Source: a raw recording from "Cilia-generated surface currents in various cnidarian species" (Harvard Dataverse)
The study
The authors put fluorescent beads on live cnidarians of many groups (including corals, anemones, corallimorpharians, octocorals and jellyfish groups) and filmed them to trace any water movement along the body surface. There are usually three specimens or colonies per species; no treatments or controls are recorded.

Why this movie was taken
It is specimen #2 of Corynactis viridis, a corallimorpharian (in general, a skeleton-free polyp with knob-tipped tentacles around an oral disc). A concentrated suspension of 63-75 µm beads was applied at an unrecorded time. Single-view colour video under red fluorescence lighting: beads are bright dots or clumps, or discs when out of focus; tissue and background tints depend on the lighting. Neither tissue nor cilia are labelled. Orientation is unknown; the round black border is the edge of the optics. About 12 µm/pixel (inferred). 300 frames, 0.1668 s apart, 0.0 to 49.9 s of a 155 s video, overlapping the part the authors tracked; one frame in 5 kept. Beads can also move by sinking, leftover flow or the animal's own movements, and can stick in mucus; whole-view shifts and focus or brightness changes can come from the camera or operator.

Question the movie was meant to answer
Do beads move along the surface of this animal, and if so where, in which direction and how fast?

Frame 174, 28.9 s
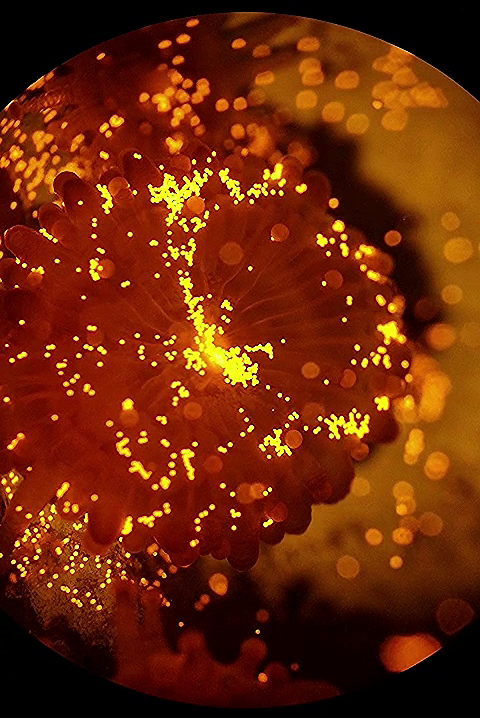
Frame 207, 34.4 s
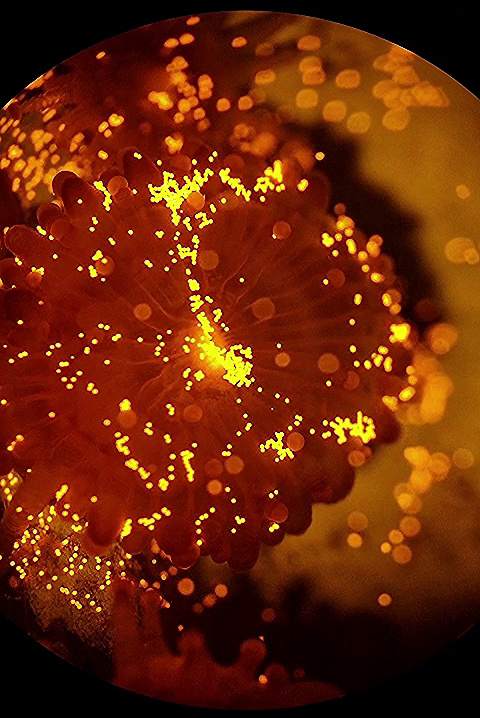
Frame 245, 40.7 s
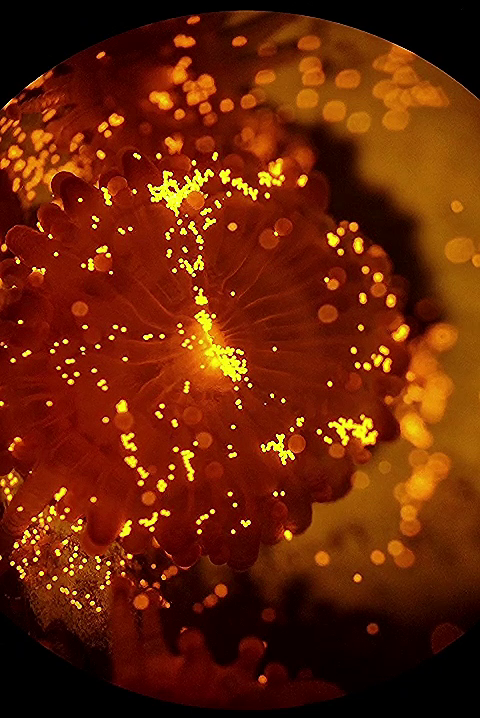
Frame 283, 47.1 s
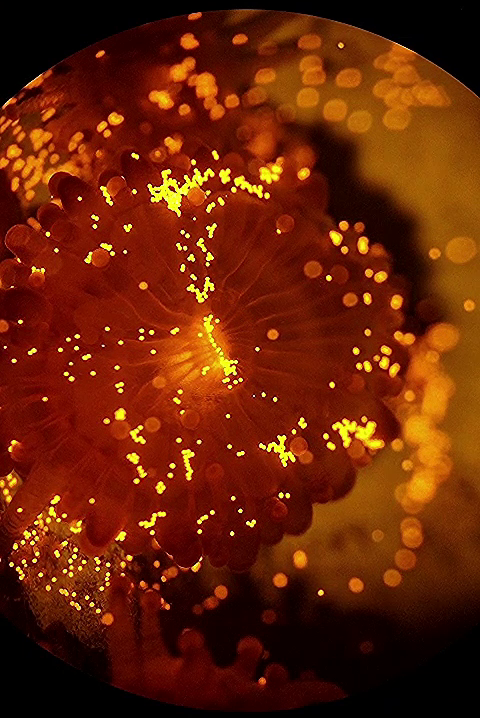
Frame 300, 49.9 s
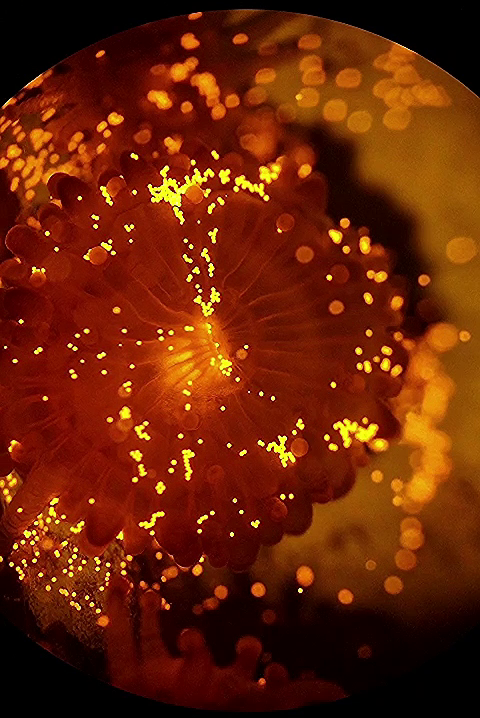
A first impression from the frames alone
The central beads vanish as a one-sided, radially banded glow grows beneath the disc. Frames: the pile thins to a sparse row along a slit with no outgoing stream, while a glow strengthens on one side only and splits into radial bands from about 43 s. Beads reach the slit from several sides, so the one-sided glow is unexplained. Established: mesenteries divide the gastric cavity into radial compartments. Inference: swallowed beads may be sent into one set of compartments, the pharynx may tilt that way, or a lip may hide beads there.

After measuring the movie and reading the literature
Striped glow beneath a polyp's disc during feeding
In two of three small anemone-like polyps, as fluorescent beads disappear at the mouth a striped glow grows around it that is best explained by swallowed beads shining through the skin; in one it stays on one side during the 50 seconds seen, in the other it starts on one side and becomes an uneven ring.

Three limits come first. No bead is resolved beneath the disc, there is no focal series, and the test of whether the dark gaps continue earlier mesentery lines was not significant (pooled r=-0.39, null fraction 0.10).

Corynactis viridis is a soft polyp whose mouth leads to a pharynx joined to the body wall by radial partitions, the mesenteries. The source paper (PMC13111671) shows currents carrying beads toward the mouth. What follows was not found in its text.

In specimen 2 the bead heap on the mouth shrinks from 2308 to 228 saturated pixels. From about frame 250 the disc to the lower left of the slit brightens from about 45 to 101, while the mirror patch and far disc stay flat. The glow has its own maximum about 0.5 mm from the slit and its edge advances about 0.3 mm in about 7 s, so scattered light from the heap does not explain it. From about 43 s three bands show. They brighten together, and the gaps brighten more slowly.

Specimen 3 also loses its heap and gains a banded glow. Two groups of sectors are bright by frame 180 while the neighbouring ones remain dark; opposite sectors rise by frame 236, before a camera brightness step. Specimen 1, viewed obliquely, keeps its beads on the disc and shows no bands. The count is therefore 2 of 3 for the glow and 1 of 3 for a glow that stays one-sided.

The best reading is ordinary swallowing, at about 92%: beads collect under translucent tissue and partitions or folds divide the light. Seen are the loss of beads, the glow, its side, bands and timing. Inferred are the depth, the partitions and the cause of the side. Sending beads to selected chambers remains at about 15%; bands rising together fit one light source in the pharynx as well as separate filling, and trend correlation is not matched by coupling of the differences (-0.19).

Could the recording have made it? A single view projects all depths, so a tilted oral cone or oblique camera could shift a central glow to one side; this was not excluded. Keeping one frame in five cannot create a trend over 10 s. Averaging and masking were used only for measurement, and the bands are visible in single frames. The 50 s excerpt can make a temporary side look permanent, which specimen 3 suggests.

The nearest opened work is PMC13319206, on ingestion and internal flow in black corals. What remains new is a modest, timed record of banded filling light in two C. viridis polyps. The remaining 105 s of this video is the first test.

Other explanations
1. Light scattered from surface beads: about 3% for the banded glow, which grows while the pile shrinks about fourfold and peaks 40 px away. It does explain the earlier diffuse halo beside the pile.
2. Exposure, focus, drift: about 2% in specimen 2 (flat control patches). In specimen 3 a brightness step inflates values after about frame 239.
3. Beads outside the body under a folded lip: about 5%; no fold is seen closing over beads in the frames viewed and the bands lie up to about 0.7 mm out on disc that carries radial lines. Untested without a focal series.
4. Beads in the pharynx lumen lighting neighbouring chambers, versus beads inside chambers: not separable, about 50:50; simultaneous rise of the three bands leans to the first.
5. Pharynx-wall grooves rather than mesenterial chambers: about 20%, raised because the alignment test was not significant.
6. Selective delivery to one set of chambers or by a siphonoglyph: about 15%. No siphonoglyph was identified.
7. Tilted cone or oblique camera producing the side: plausible, untested; bead blur by region was inconclusive.

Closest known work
PMC13319206 (opened by passages; black corals) is the nearest: natural ingestion of microalgae in Stichopathes and internal flow seen directly. Same: particles enter and are seen inside. Differs: other order and particles; no banded or one-sided glow in the passages read.
PMC13111671 (opened by passages; source): same species and method, currents toward the mouth; nothing found on the inside.
PMC8419960 (opened by passages): gastric pouch and siphonoglyph arrangement in Diadumene; anatomy, no filling test in the passages read.
PMC11816139 (abstract only): Exaiptasia consumes plastic fragments and fibres. PMC10304968 (abstract only): ingestion of tagged bacteria by Exaiptasia.
Left as new: a timed record, in 2 of 3 C. viridis polyps, of a banded glow spreading under the disc as beads leave the mouth. A search for 'Corynactis viridis' returned nothing relevant, which is weak evidence of absence.

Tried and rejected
Brightness, focus or drift artefact in specimen 2 (controls flat). Surface halo (wrong sign and place). The -0.99 correlation as proof of transfer (differences -0.19). Alignment of gaps with earlier lines as proof of mesenteries: best single offset r=-0.61, null 0.05, but offsets ranged down to -0.11 and the pooled test gave null 0.10. Separate onset of bands in specimen 2: not seen, they rise together. Disc tilt from bead blur: inconclusive. Specimen 3 boxes in a check missed part of the lobes, were near constant for the right lobe, and were replaced by sectors; there the 25-75 degree sectors already read 62-71 at frames 90-120 beside the bead pile, so their exact onset cannot be timed. Values after its brightness step are not used.

